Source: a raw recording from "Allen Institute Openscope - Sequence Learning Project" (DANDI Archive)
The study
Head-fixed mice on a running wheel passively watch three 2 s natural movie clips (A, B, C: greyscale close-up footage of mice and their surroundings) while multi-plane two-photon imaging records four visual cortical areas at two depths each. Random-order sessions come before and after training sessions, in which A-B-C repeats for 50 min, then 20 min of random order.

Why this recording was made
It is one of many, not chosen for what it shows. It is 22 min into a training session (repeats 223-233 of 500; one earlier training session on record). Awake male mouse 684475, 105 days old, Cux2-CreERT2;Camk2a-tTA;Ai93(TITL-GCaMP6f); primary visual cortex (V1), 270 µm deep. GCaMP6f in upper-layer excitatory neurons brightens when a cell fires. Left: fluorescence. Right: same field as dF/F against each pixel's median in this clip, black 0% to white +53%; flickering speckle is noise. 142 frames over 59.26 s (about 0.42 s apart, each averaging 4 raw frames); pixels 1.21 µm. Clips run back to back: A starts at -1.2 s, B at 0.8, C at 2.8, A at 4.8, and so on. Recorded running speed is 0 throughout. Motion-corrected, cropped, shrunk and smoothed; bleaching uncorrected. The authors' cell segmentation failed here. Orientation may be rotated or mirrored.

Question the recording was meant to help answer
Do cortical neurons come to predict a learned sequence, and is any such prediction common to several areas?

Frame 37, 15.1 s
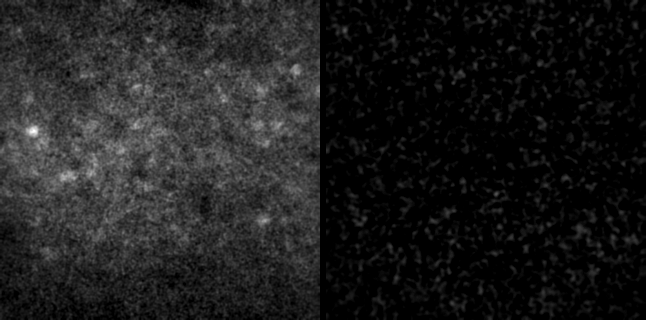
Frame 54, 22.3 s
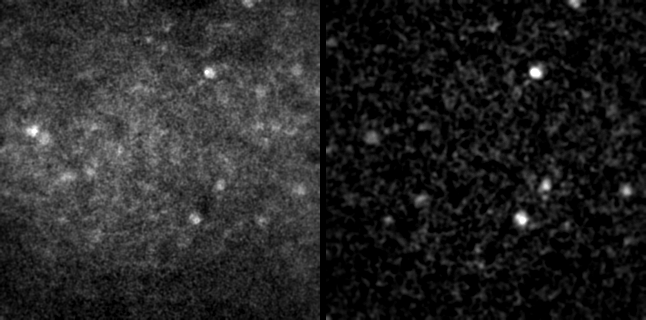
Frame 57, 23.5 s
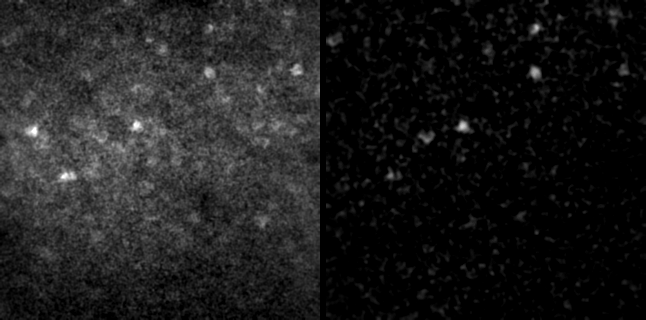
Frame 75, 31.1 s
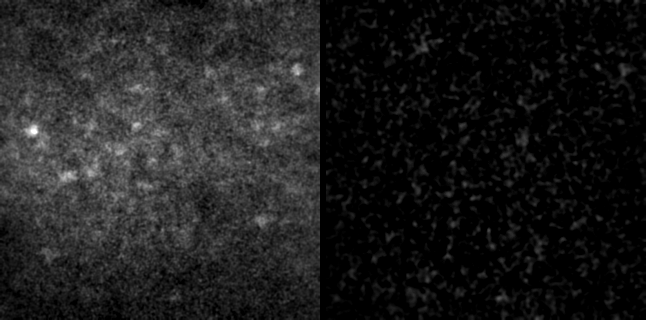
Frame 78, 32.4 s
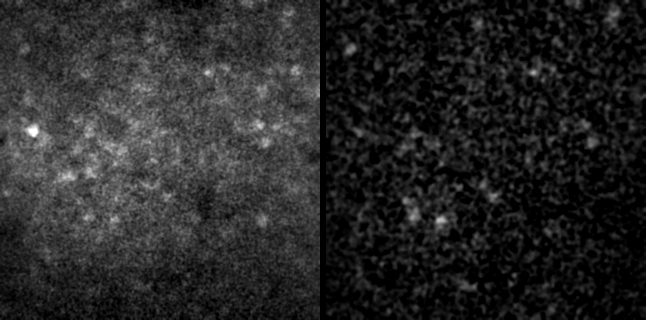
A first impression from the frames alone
Clip responses may repeat in runs of adjacent passes rather than skipping passes at random. Seen: matched groups often come in neighbouring passes. Late C at 34.0 and 40.3 s shares several cells. Late A at 48.3 and 54.2 s shares the brightest raw cell, an edge-cut cell and the central cell. A central soma at or very near the same place fires in C at about 10.1 and 16.4 s and is silent at 22.3 s. Exceptions exist, such as late-A firing at 6.3 s and late-C firing at 4.6 s returning many passes later. Inference: the picture may define a pool of eligible cells, while a state lasting one to three passes (6-18 s) selects among them. That would be a fast form of representational change, distinct from independent trial-to-trial failure. Excitability bouts, adaptation or gaze could produce it.

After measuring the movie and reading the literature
Neighbouring film repeats resemble each other, clip aside
In one minute of mouse visual cortex recording, neighbouring repeats of a film look slightly more alike than distant ones, but cells are just as similar when compared at the wrong moment of the film, so slow firing changes explain much of it and a state that picks which clip-driven cells respond is only hinted at.

The decisive tests, all 500 repeats with pupil and gaze removed, cannot be run on this 59 s excerpt. What follows rests on nine complete passes.

The first reader saw groups of V1 cells recur in neighbouring passes of a film clip, and proposed that the picture sets a pool of eligible cells while a state lasting one to three passes picks among them.

The examples hold up unevenly. Late C at 34.0 and 40.3 s shares eight active cells: one fires almost without pause through C, A, B, C and A, two also fire between, and five are mainly late-C-locked and then silent. The brightest cell shared by late A at 48.3 and 54.2 s stays bright through B and C. The edge cell is late-A-locked, in passes 0, 1, 8 and 9. The central cell at 10.1 and 16.4 s is two cells 12 um apart.

Across 117 ROIs, adjacent passes are more similar than distant ones (excess 0.075, p=0.035). Compared at the wrong moment of the film, they are just as much more similar (0.072, p=0.008); the difference is 0.004 (p=0.43) and does not depend on where a pass is cut. Clip-specific similarity shows no lag-1 advantage (0.006, -0.026 to 0.036). Slow firing changes that ignore the film therefore account for much of the effect here. They sit in a minority of cells: 3 of 117 have a bout over 4 s, and without the 12 slowest the excess halves.

Several results go against this reading. Of 64 same-phase recurrences 21 fall at lag one, 33% against 23% expected (p=0.035; 0.005 and 0.008 at other thresholds), though only 17 of 117 ROIs contribute and the result weakens to p=0.013-0.107 without the late-C group and off-phase recurrences. In AM movie rec_16015304 the clip-specific part itself falls after four passes. The population effect appears in only 1 of 3 other sequence movies, and sign-flipped noise gives a small excess too, so chance or slow baseline is a live rival. Averaging four frames could not link passes 6 s apart; a short excerpt with one active stretch could exaggerate the effect.

Seen: a neighbour effect, largely not phase-specific in this movie. Untested: its cause, since running was zero and no eye data exist. Nearest known is PMC9481246, where slow pupil-linked state shapes similarity of V1 movie repeats; PMC4534383 separates additive from multiplicative variability, and PMC8397750 describes sparse episodes of variable gain. Only the 6 s scale is left as new.

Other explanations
(a) State selecting among clip-eligible cells in runs of one to three passes (the reader's reading), about 20%. For: event lag-1 fraction; five late-C cells in two neighbouring passes only; residual p=0.047 and falling clip-specific similarity in rec_16015304. Against: difference p=0.43 and residual p=0.32 in this movie; skipping cells, such as (85,168) in C of passes 0, 4, 7 and the edge cell in late A of passes 0, 1, 8, 9. Simulated runs of 2-3 passes would be seen with power about 0.55-0.94, with the caveat under tried and rejected.
(b) Independent failures plus chance, about 20%. For: nine passes, 8 adjacent pairs; examples picked by eye; sign-flipped noise gives 0.034 here and 0.063 in rec_16015304; absent in two other sequence movies. Against: off-phase p=0.008.
(c) Gaze: similar eye position in neighbouring passes. Not testable; a possible cause of (a).
(d) Making of the movie. Averaging 4 raw frames (0.42 s) cannot join passes 6 s apart. The 59 s excerpt can: with ten passes one active stretch (about 32-45 s) or slow change weighs heavily, and it cannot show whether runs are typical. One optical plane cannot separate slow axial drift or out-of-focus light; sign-flipped signals show some slow baseline change. The brightest cell is capped by the display. In-plane shift at most 0.4 px; mean intensity 647.5 to 652.2.
(e) Indicator decay: GCaMP6f is too fast for 6 s (established knowledge).

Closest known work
Nearest: PMC9481246 (opened in passages): mouse V1, Neuropixels; similarity between natural-movie repeats falls with pupil change, with the same trend within blocks; state changes slowly and includes a stimulus-independent setpoint. Same: slow state shaping repeat similarity. Left as new: only the 6 s scale in one still mouse and the in-phase versus off-phase comparison; no new mechanism.
PMC8397750 (opened in passages): sparse V1 movie episodes fixed in time, variable in gain over trials and weeks; the passages read give no pass-lag analysis.
PMC4534383 (opened in passages): V1 variability as multiplicative gain plus additive offset; different stimuli and time scale.
PMC8397766 (opened in passages): movie responses drift over weeks.
PMC10619982 (opened in passages): movie-fields, odd/even stability. It cites Deitch et al. 2021, which I could not find or open.

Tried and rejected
My first wording credited "bouts" in general; a count found bouts over 4 s in only 3 of 117 ROIs here, 2 of 73, 4 of 83 and 0 of 62 in the other sequence movies, so it is narrowed. First simulation had too strong a clip component; redone weaker. Its background, and the per-cell circular-shift null, keep each cell's own 6 s recurrences and runs, so the fact that they equal or exceed the data is not used against gating; only relative power is. The brightest cell was missed in a check (wrong coordinates) and a check (noise taken from the whole trace); redone as percent change in a check. A check crashed after the main movie; replaced by checks. Leaving out one pass moved the excess between 0.034 and 0.104, one ROI between 0.057 and 0.082.

